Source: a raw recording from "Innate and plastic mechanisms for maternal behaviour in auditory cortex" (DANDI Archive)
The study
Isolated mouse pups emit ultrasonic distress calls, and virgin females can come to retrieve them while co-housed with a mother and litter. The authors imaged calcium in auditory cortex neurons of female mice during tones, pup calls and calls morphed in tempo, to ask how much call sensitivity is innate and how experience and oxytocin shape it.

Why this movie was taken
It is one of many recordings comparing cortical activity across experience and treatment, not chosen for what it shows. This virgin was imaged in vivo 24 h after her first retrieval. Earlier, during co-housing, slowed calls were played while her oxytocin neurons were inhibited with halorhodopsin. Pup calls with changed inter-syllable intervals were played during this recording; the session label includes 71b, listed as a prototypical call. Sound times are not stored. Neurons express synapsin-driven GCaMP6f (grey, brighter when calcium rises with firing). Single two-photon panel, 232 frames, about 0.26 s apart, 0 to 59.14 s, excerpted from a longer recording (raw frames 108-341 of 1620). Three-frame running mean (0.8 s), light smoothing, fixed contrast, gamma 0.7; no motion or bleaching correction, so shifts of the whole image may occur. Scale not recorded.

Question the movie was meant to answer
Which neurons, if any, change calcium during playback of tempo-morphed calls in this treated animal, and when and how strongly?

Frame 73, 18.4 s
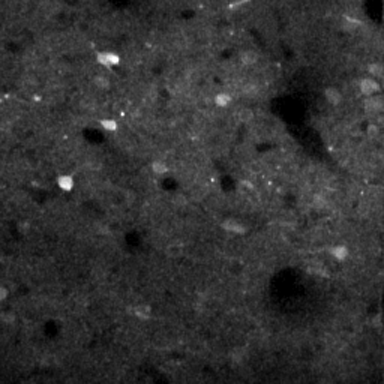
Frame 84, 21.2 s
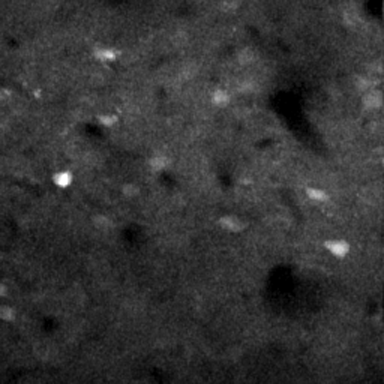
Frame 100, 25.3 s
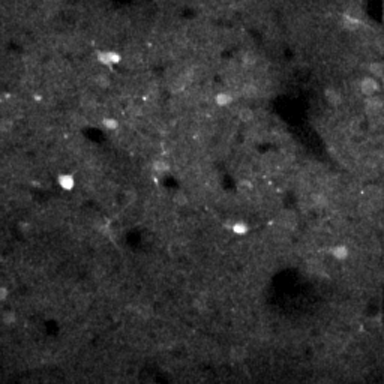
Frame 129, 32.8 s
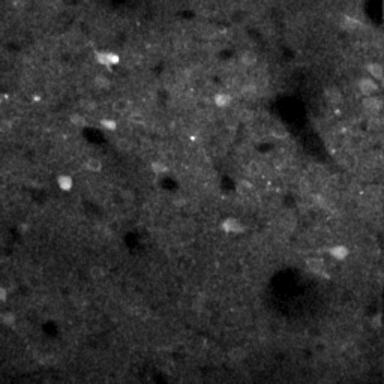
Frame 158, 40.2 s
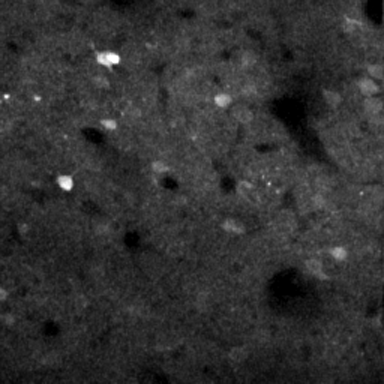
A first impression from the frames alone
One set of processes relights about a second after the tissue settles, at near-regular intervals of about 12 s. The same branch, spot and beads light at about 12.5-13.1, 24.8-25.9, 37.6-38.9 (partly) and 48.6-49.4 s, so intervals are roughly 11-13 s. From the notes, the first four movements end near 11.5, 24.3, 36.4 and 47.5 s, which puts recruitment about 0.5-1.5 s after settling each time. After the fifth movement (to 55.8 s) the branch does not visibly relight, and ring somata brighten instead. A fixed lag would fit input tied to the end of movement, such as arousal decay, a motor-related signal or rebound from inhibition. A repeated stimulus driving both movement and activity would fit equally well. Activity hidden during the movement, seen only once the plane returns, is the main alternative. It is weakened at 12.5-13.1 and 48.9-49.4 s because the tissue had already settled. The spot also flashes alone near 19.2 s, so movement is not required.

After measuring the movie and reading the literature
Two nerve fibre groups flicker, no proven rhythm
In one minute of film from a mouse's hearing cortex, what looked like one group of nerve fibres relighting every 12 seconds after tissue movement is two groups with different timing, each clearly lit after three of five movements, which is too few to show a rhythm or a link to movement.

The decisive tests cannot be run: this 59 s excerpt has no sound times, no behaviour record and no depth trace, and covers 14% of the recording. Within that limit, thin nerve processes near a small vessel in this mouse's auditory cortex really do brighten repeatedly. After registration the transients reach about 5-21 robust SD.

The claim that one set relights after four movements about every 12 s does not hold. Set A, a vertical branch with two beads, lights at 12.3, 25.3 and 48.9 s: after three of five movements, by 1.0-1.5 s. Set B, a spot with a dash, a dot and a diagonal neurite, lights clearly at 12.0, 24.3 and 37.6 s, also after three of five, and again at 18.9 s, nearly 8 s after settling. At 37.6 and 19 s B is bright while A is at baseline. This survives rebuilding each template from each event. Correlations are 0.79-0.92 within sets and 0.27-0.54 between them. Intervals are 13.0 and 23.6 s for A and about 7, 5 and 13 s for B; merging the two produced the apparent rhythm.

Several measurements go against my reading. B is weakly active near 48 s (2.3-4.7 SD), so there the separation is graded and B arguably follows four of five movements. B's event count varies from two to five with threshold, while A's stays at three. Shift tests give p=0.02-0.04, and six of 62 scanned blocks followed three movements (p=0.019). But the sets were chosen after viewing, those six blocks are A or in step with it, and there are only five movements. Population onsets after settling are borderline (p=0.05; 0.10). None of five other movies shows a significant excess, a weak test.

A focus artefact is unlikely: the tissue around A matches A's lit periods almost as well in the skipped third turn (0.70-0.74 against 0.73-0.74), compared with 0.47 for moving versus still frames. After movement 5 the match to the first event is poor (0.64), so A's absence there is less certain. A rises from dark settled frames each time, excluding mere revelation of ongoing activity for A, though not for B at 24.3 s. The running mean blurs onsets by about a frame but cannot create these events; the short excerpt can create apparent regularity.

I favour sparse activity of two separable neurite sets with chance alignment (about 55%). Post-movement arousal and sound driving both are about 20% each, untested. Whether the sets are different cells, or branches of one, and whether axons or dendrites, is unknown. The nearest opened paper, PMC13326863, already reports twitch-related activity and tone-triggered whisking in auditory cortex; nothing firm remains as new. The source article could not be opened; only its record and abstract were checked.

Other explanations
1) Post-movement, arousal-linked input: ~20%. For: A lags 1.0-1.5 s in 3 of 5 bouts; B in 3 of 5, or 4 counting the weak one; borderline population rise. Against: A skips bouts 3 and 5; B fires at 19 s; 0 of 5 other movies significant. No behaviour trace, so untested.
2) Sound drives both movement and activity: ~20%. For: calls were played; tones can trigger twitches (PMC13326863). Against: no significant population period; a non-periodic schedule is not excluded. Sound times missing, so untested.
3) Focus artefact: ~5%. Against: around A, the skipped third turn (37.9 s) matches A's three lit periods at 0.70-0.74, against 0.73-0.74 among those lit periods and 0.47 for moving versus still frames; around B, 49.2 s matches B's lit periods at 0.79-0.82, normal for still frames. For: 49.2 vs 19.2 s around B (0.79) and 37.9 vs 49.2 s around A (0.70) lie below the still-pair lower quartile; after movement 5 (57.3 s) the plane around A matches 12.8 s poorly (0.64, below the 5th percentile), so A's absence there is less secure. Background matching in 2D is only a coarse depth test.
4) Ongoing activity hidden by movement and revealed on return: rejected for A and for B at 12 and 37.6 s, which start from dark settled frames; not excluded for B at 24.3 s. Firing while out of plane cannot be tested.
5) Movement required: rejected for B by 19 s; open for A.

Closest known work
Nearest: PMC13326863 (opened): mouse auditory cortex, two-photon; 399 of 6,359 neurons (6.3%) modulated by spontaneous whisking/twitches, and tones trigger whisking. Same area and same sound-movement-arousal confound; somata, tracked behaviour, aligned to whisking events. Left as new: at most a fibre lit 1.0-1.5 s after tissue settling in 3 of 5 bouts, not above what selection could give.
PMC10238096 (opened, passages): cholinergic and noradrenergic cortical axons aligned to whisking/walking onset and offset; identified axons, other areas.
PMC11281783 (opened, passages): cholinergic axons in visual cortex signal locomotion state; no post-offset relighting in passages read.
PMC7318612 (opened, passages): depth motion can fake bouton signals.
PMC10499203 (opened, passages): auditory cortex tracks locomotion speed.
PMC5883328 (not opened; abstract): arousal effects across sensory cortex.

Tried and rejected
One unit: rejected at 37.6 and 19 s (B lit, A at baseline); at 49 s graded (A strong, B weak).
~12 s rhythm of the fibres: A 13.0 and 23.6 s; B irregular.
Template circularity: templates built from each event separately agree.
Focus return: global and local plane matching, local re-registration; not supported, with weaker assurance after movement 5.
Processing: the 3-frame running mean blurs onsets by about one frame (0.26 s), lowers independence of neighbouring frames and shortens apparent lags slightly; it cannot create events 5-24 s apart or A/B differences. It is a single plane, no projection. The excerpt (234 of 1,620 raw frames, 14%) could well produce apparent regularity.
Stimulus comb at 5.12 or 10.24 s: no significant period.
Population relighting: p=0.05 or 0.10; 0 of 5 other movies.

